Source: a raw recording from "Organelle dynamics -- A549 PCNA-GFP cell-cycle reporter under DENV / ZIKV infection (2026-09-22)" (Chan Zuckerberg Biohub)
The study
Live A549 human lung adenocarcinoma cells, endogenously tagged with PCNA-GFP, were left uninfected (well C2) or infected at MOI 5 with dengue (C3) or Zika virus (C4), 28 fields per condition, 70,000 cells seeded per well. They were imaged in 3D on the mantis label-free and light-sheet microscope. The collection allows cell-cycle state and cell appearance to be compared across conditions.

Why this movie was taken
It is one Zika field from well C4, not chosen for what it shows, and may be uneventful. Left: PCNA-GFP fluorescence (white), a reporter of S-phase DNA replication foci. Right: label-free phase of the same field, one plane. 91 frames, 30 min apart, 3 to 48 h after infection; 0.227 µm per pixel. Infection began before filming, and no channel reports which cells are infected. Fluorescence is a projection that may not span the cells' whole depth, shown with gamma 0.55 and fixed contrast; the brightest parts can saturate. Bleaching, drift and focus are uncorrected. Fields of one well can overlap, so they are not independent replicates.

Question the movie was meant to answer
How, if at all, do PCNA signal, cell-cycle behaviour and cell appearance change over time in a Zika-exposed culture, compared with uninfected and dengue-exposed wells?

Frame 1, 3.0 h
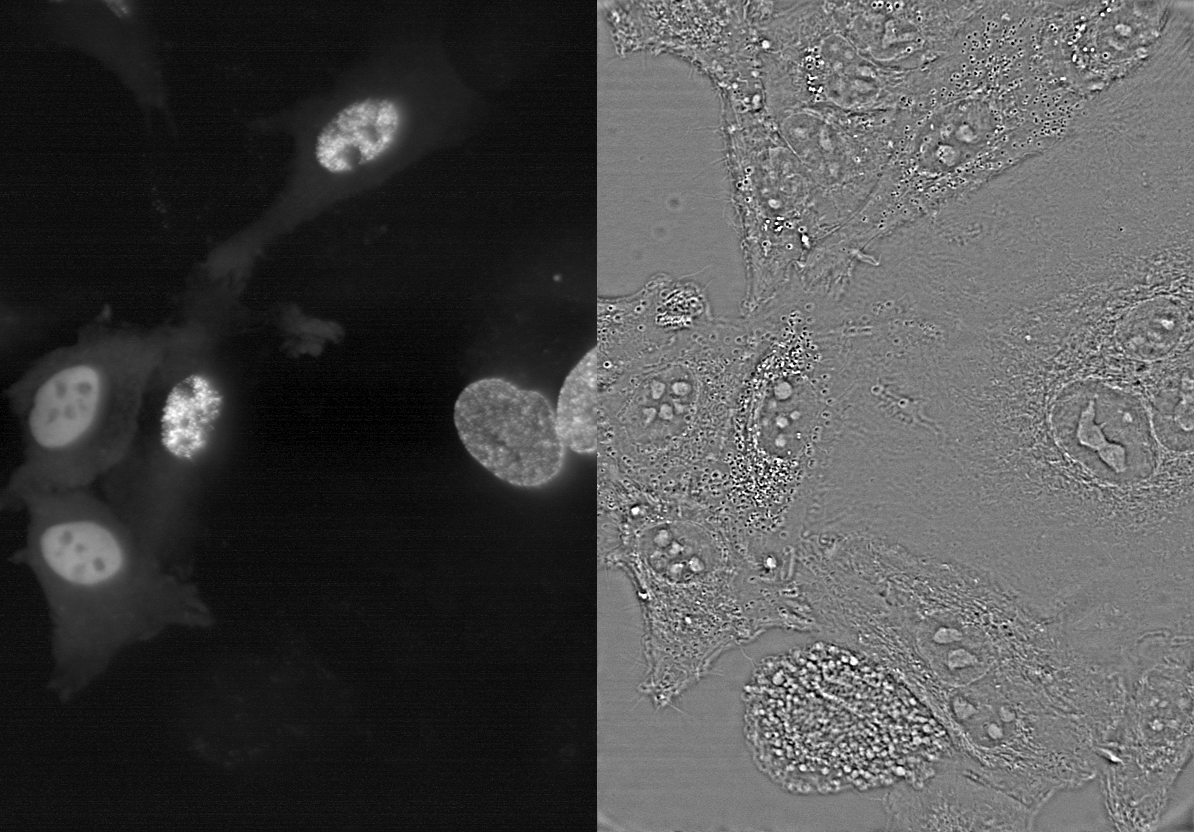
These A549 lung carcinoma cells are asynchronous, and PCNA-GFP shows where each one stands in its cycle. PCNA is the sliding clamp that tethers polymerases to DNA: it is spread through the nucleoplasm in G1 and G2 and gathers at replication sites in S phase. Two neighbouring nuclei have smooth PCNA broken only by nucleoli, so they are in G1 or G2, which one frame cannot separate. The elongated cell above and the small nucleus beside the pair carry dense, bright foci and are copying DNA. The very large, widely spread cell has at least two oversized, touching nuclei with fine PCNA puncta and a bright rim, suggesting S phase in a probably polyploid, multinucleate cell. Several nuclei visible in phase have almost no PCNA-GFP, perhaps because those cells are quiescent or express little tagged protein, so their cycle state is unreadable.

Zika is an RNA virus that replicates in the cytoplasm on remodelled ER; in other work it can disturb the cell cycle and cause vacuolation and death. At 3 h most cells are flat and attached, with clear nucleoli. One rounded cell is packed with granules or vesicles, probably stressed or dying, but so early this cannot be assigned to Zika. The movie tests whether S phases finish, divisions follow and cytoplasm changes.

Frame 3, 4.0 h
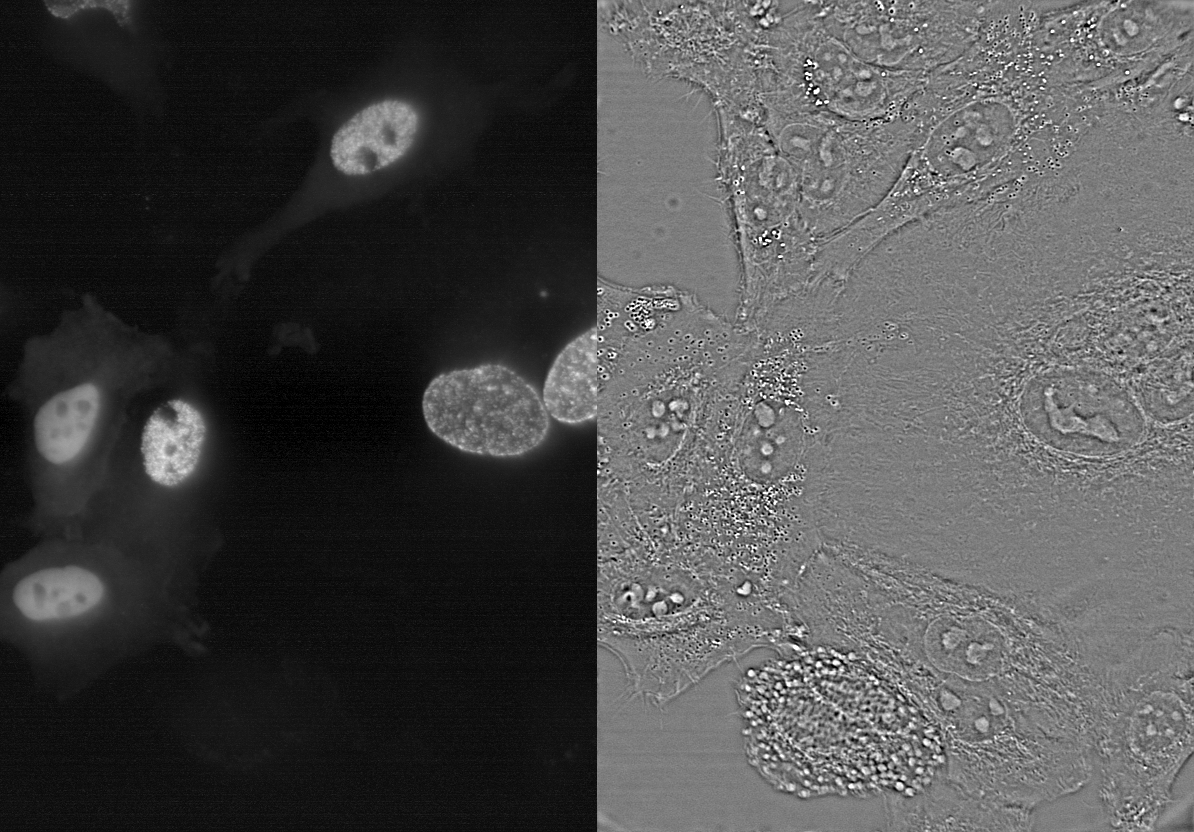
Replication continues without any visible change of cycle stage, while the cells move and reshape. The small nucleus and the elongated cell's nucleus keep their many PCNA foci, so their S phases are still running, as expected for a process that usually takes many hours. In the small nucleus, the coarse, bright clusters become finer and more even as the nucleus broadens. Its cell also flattens, and its crowded granules spread out. Flattening probably separates foci that overlapped in projection, although a shift in which replication domains are active, or in focus, could contribute.

The giant cell's paired nuclei turn and shift but keep their puncta, strengthening the S-phase reading. The two smooth nuclei stay smooth, so neither has entered S phase; the lower one moves as its cell reshapes, consistent with migration. The granule-packed cell remains intact and attached, making rapid death less likely. None of this distinguishes Zika's effect from ordinary A549 behaviour.

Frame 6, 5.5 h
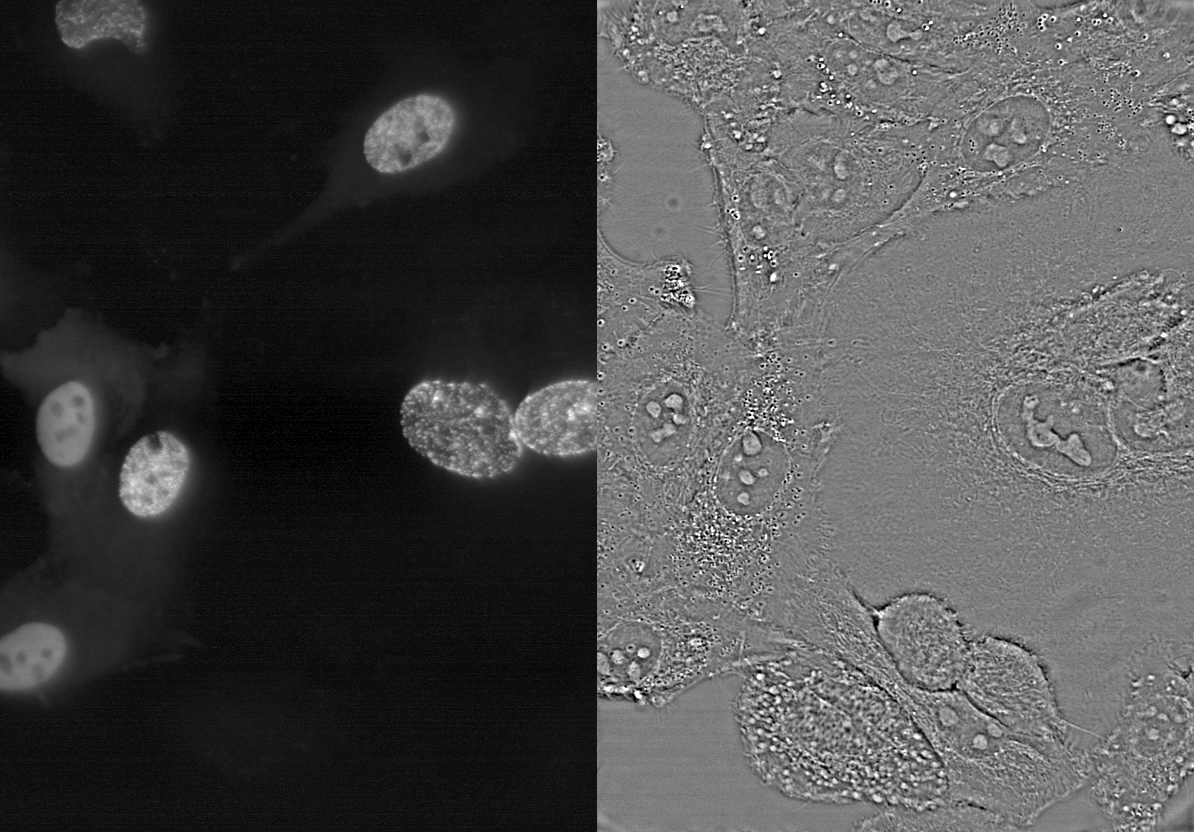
The cell beside the granule-packed one goes through mitosis: its nucleus loses its clear outline and nucleoli by 5.0 h, and by 5.5 h two rounded daughters lie side by side. A second cell, overlying the giant cell, rounds up at 5.0 h and is flatter with new internal borders at 5.5 h; it probably divided too, but the field edge hides the outcome. The clear divider has almost no PCNA-GFP, so I correct my earlier suggestion: weak signal need not mean quiescence, and low tagged expression is likelier here. Division remains possible, though this cell's infection status is unknown.

The giant cell's nuclei move on through S phase. Fine PCNA puncta give way to discrete, brighter foci over darker nucleoplasm, as when replication shifts from dispersed early domains to clustered later ones, although focus could contribute. The small and elongated nuclei are still replicating, and the two smooth nuclei remain outside S phase.

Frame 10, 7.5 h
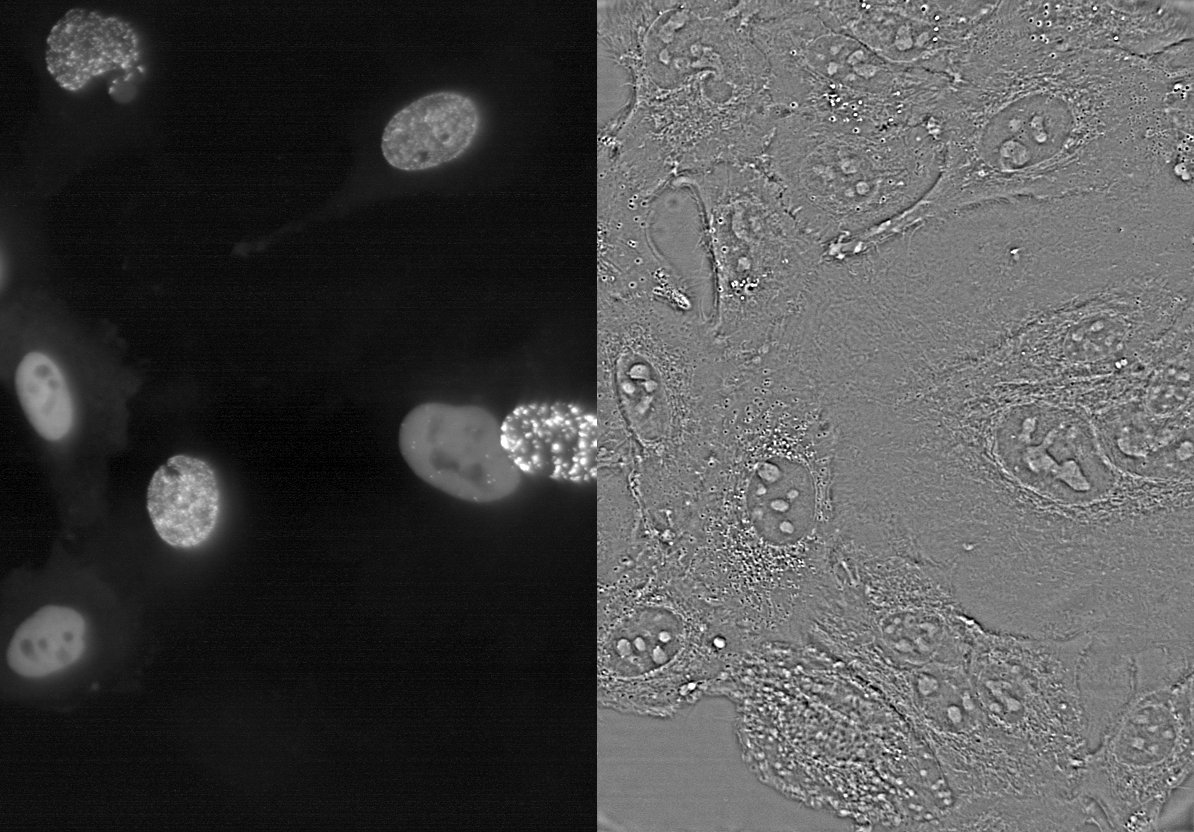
One of the giant cell's paired nuclei finishes S phase and enters G2, confirming the late-replication reading. Its PCNA foci become coarser and brighter by 6.5 h, thin out by 7.0 h, and are nearly gone by 7.5 h as the nucleoplasm fills with smooth signal. Clamps are probably being unloaded and returning to the soluble pool as the last domains finish. The touching nucleus still has large, bright foci, so it lags by at least half an hour. If the two share cytoplasm, completion still depends on each nucleus's own remaining replication; separate cells remain possible.

The kidney-shaped nucleus also develops more discrete foci, consistent with advancing S phase. The small and elongated nuclei are still replicating, and the two smooth ones have not started.

The divider's daughters have flattened and rebuilt nuclei with nucleoli, so they exited mitosis normally. Nuclei visible in the cells over the giant one support division there too. The granule-packed cell persists. Nothing here indicates a Zika-induced block.

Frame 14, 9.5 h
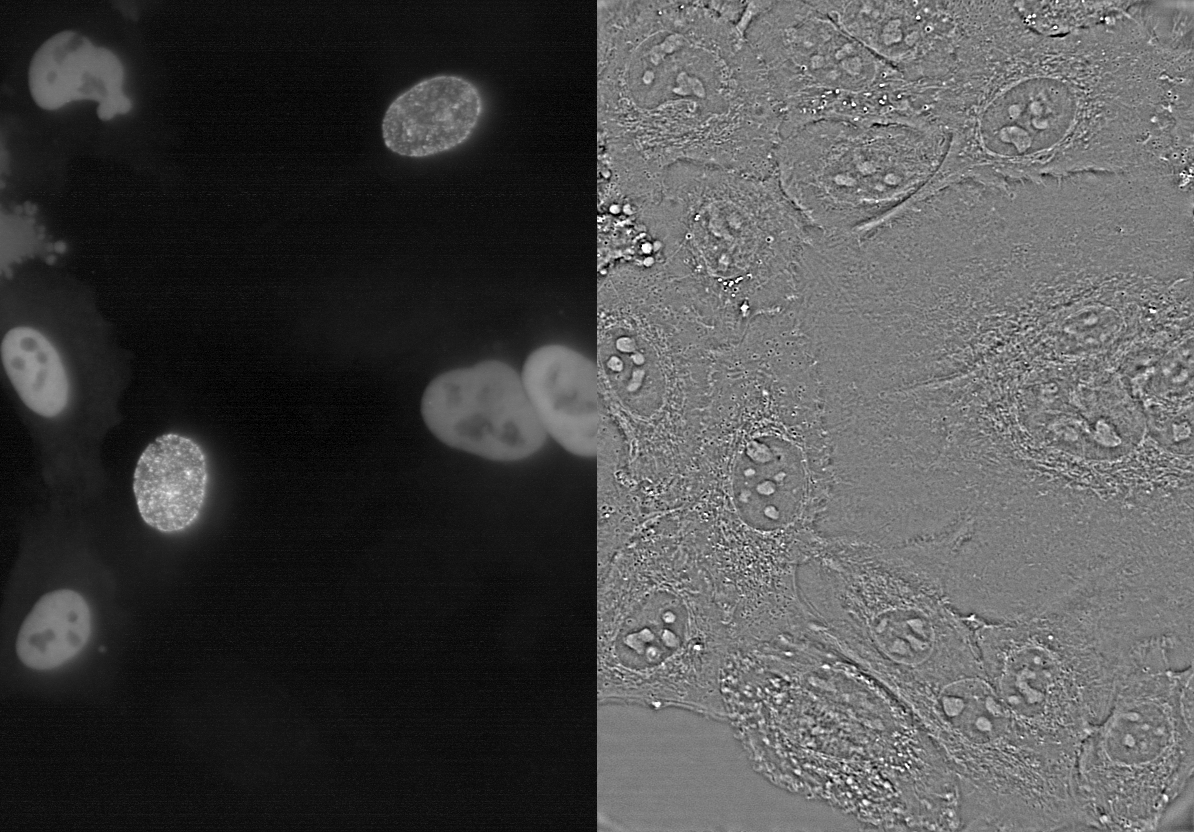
Two more nuclei finish S phase, with an abrupt ending in each. The giant cell's lagging nucleus loses nearly all its large PCNA foci between 7.5 and 8.0 h, leaving a few late specks in smooth nucleoplasm. This completion so soon after its partner's fits shared cytoplasm or recently related cells, but does not prove either. The kidney-shaped nucleus keeps discrete foci through 8.5 h, has only a few at 9.0 h and is smooth by 9.5 h. As its last domains finish, clamps are probably unloaded into the soluble pool; both nuclei are now in G2.

The small and elongated nuclei are still replicating. By 9.5 h their puncta are sharper and line the nuclear edge, suggesting a move toward mid-S, when peripheral heterochromatin replicates.

At the field edge, a cell rounds and blebs while PCNA-GFP fills its body rather than a nucleus. Mitotic entry after envelope breakdown or early death could explain this; neither implicates Zika yet.

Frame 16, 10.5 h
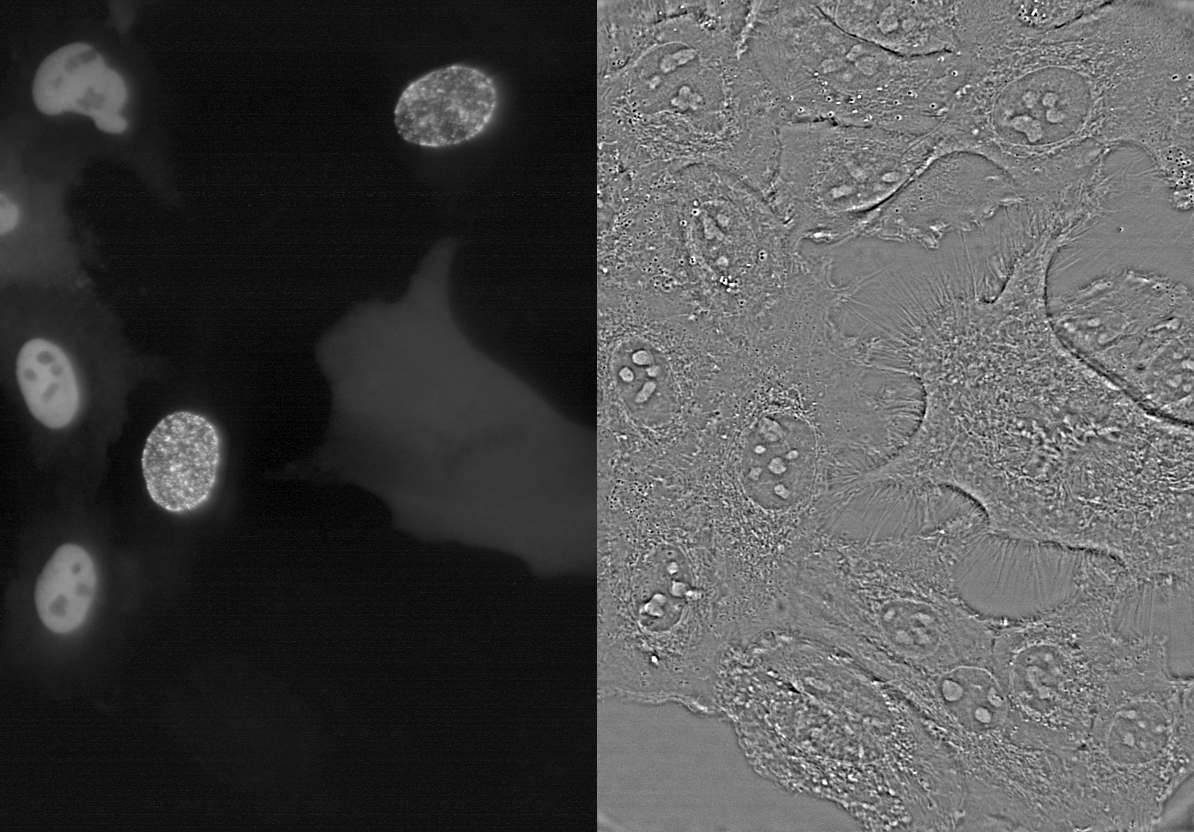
The giant cell enters mitosis, and both its nuclei do so together. At 9.5 h PCNA-GFP is confined to the paired nuclei; by 10.0 h it has spread through the cytoplasm, with only ghosts of nucleoli left, so both envelopes have lost their barrier within the same half hour. Such synchrony strongly supports one shared cytoplasm, where the same mitotic kinase activity probably reaches both nuclei. By 10.5 h the nucleoli are gone, rod-like bodies in phase are probably condensed chromosomes, and the cell has retracted, leaving fibres attached to the substrate. These features favour mitosis over lytic death. G2 lasted roughly two to two and a half hours, with no sign of arrest.

The blebbing edge cell flattens and regains a small PCNA-positive nucleus, so I now read it as probably exiting mitosis rather than dying.

In the elongated nucleus, PCNA foci become brighter and more discrete, consistent with advancing S phase; the small nucleus is still replicating. The two smooth nuclei remain outside S phase.

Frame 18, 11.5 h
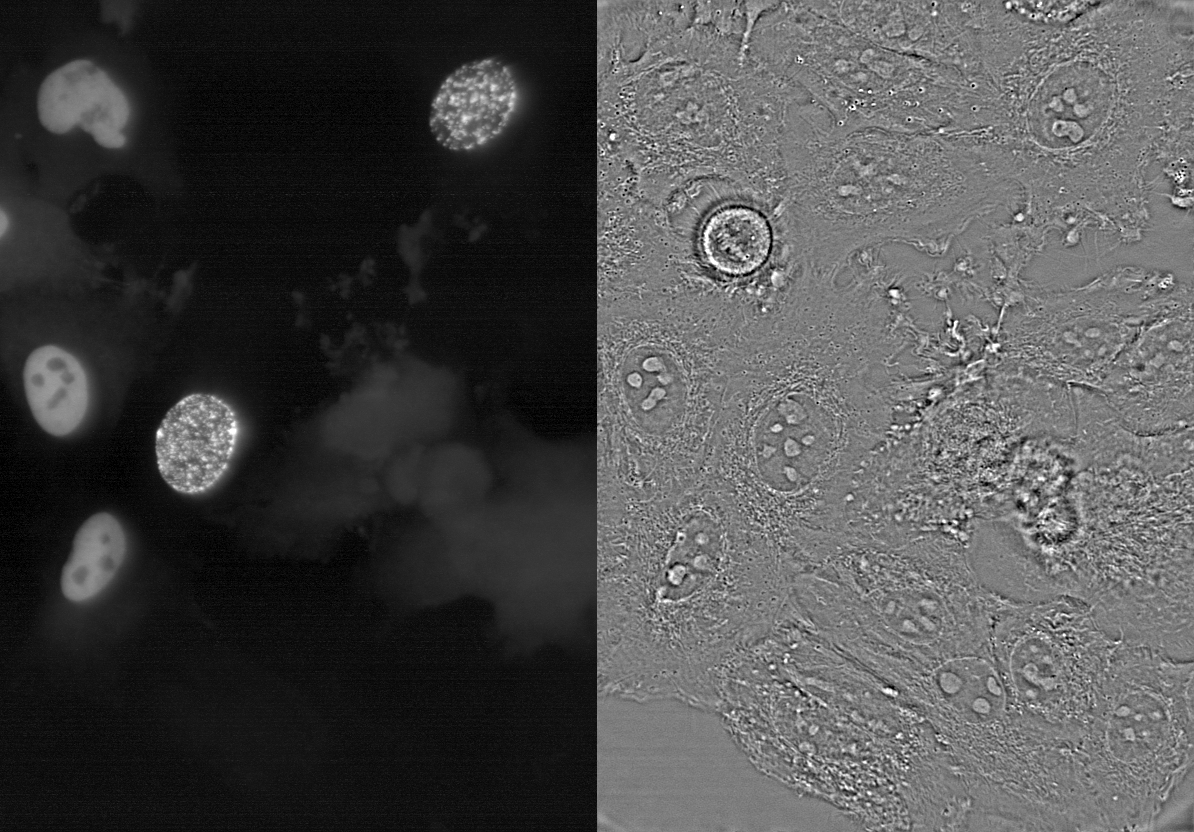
The giant cell is probably leaving mitosis through an irregular, perhaps multipolar division. By 11.0 h it has contracted into a thicker body with sharp edges and retained PCNA-GFP, which argues against membrane rupture. By 11.5 h it has become several unequal lobes, with a blebbing mass between granular, spreading regions, and PCNA-positive fragments where retraction fibres stood. Blebbing and rapid respreading fit anaphase and cytokinesis, and pooled chromosomes with extra centrosomes could split it several ways. Fragmentation after failed mitosis remains possible; reformed nuclei would settle this.

A neighbouring cell with little PCNA-GFP also enters mitosis: its nucleus loses its outline by 11.0 h, and it is rounded by 11.5 h.

In the kidney-shaped G2 nucleus, nucleoli shrink and fade, perhaps early prophase. PCNA foci become more discrete in the elongated nucleus and brighter at the edge of the small one, consistent with advancing S phase. The two smooth nuclei remain outside S phase.

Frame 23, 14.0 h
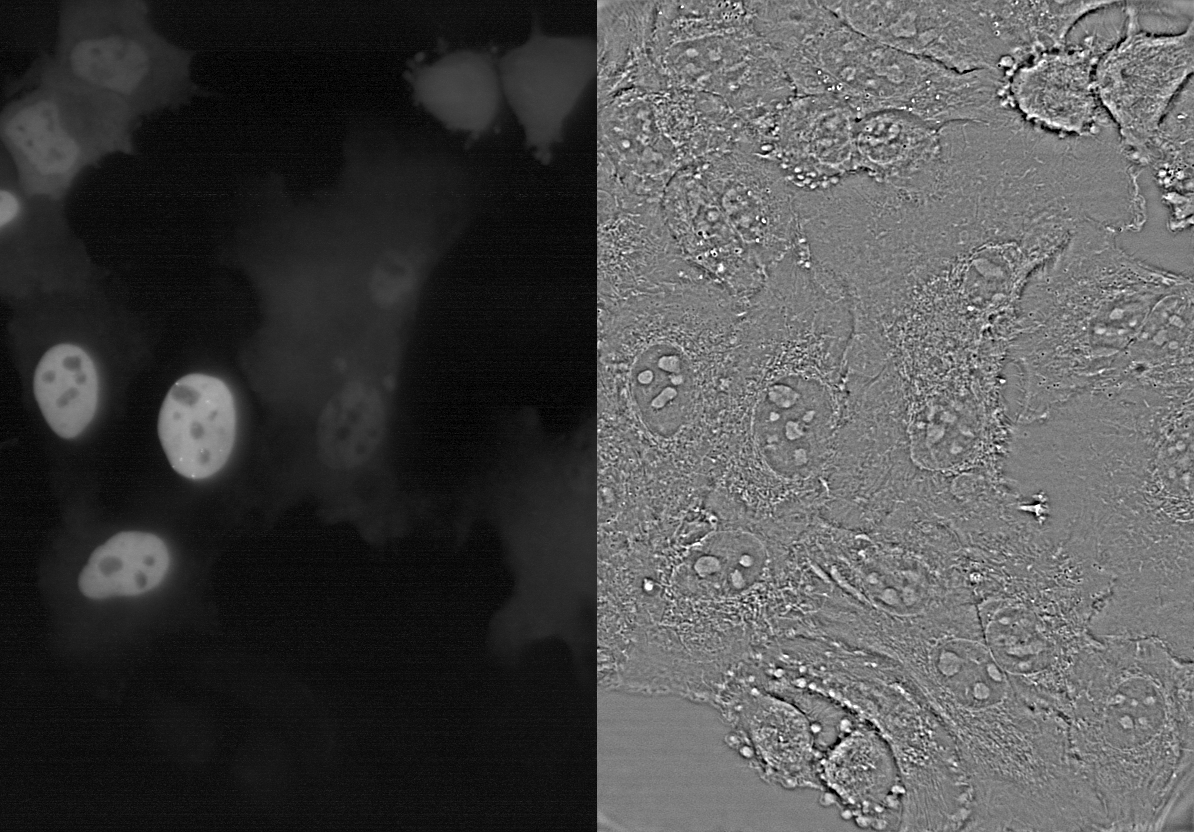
The culture keeps cycling, with several divisions and no visible Zika-associated block. The kidney-shaped nucleus's cell rounds with PCNA-GFP throughout by 12.0 h, confirming the suspected prophase, then splits by 12.5 h; its daughters' nuclei regain PCNA as envelopes rebuild. The elongated nucleus loses its foci by 12.5 h, enters mitosis by 13.5 h and is two daughters by 14.0 h, so its G2 lasted under 1.5 h. Three weakly labelled cells also divide, including one in the granular region by the lower free edge.

The small nucleus finishes S phase after at least 10.5 h. Its foci coarsen until 13.5 h, when a few large late-replicating clusters probably remain; by 14.0 h only specks remain in a smooth nucleoplasm.

The giant cell survives mitosis: one respread lobe now holds two separate, unequal, PCNA-dim nuclei, supporting uneven chromosome segregation and apparently incomplete separation of that lobe. The two smooth nuclei have shown no S phase for 11 h, so prolonged G1 or arrest is possible.

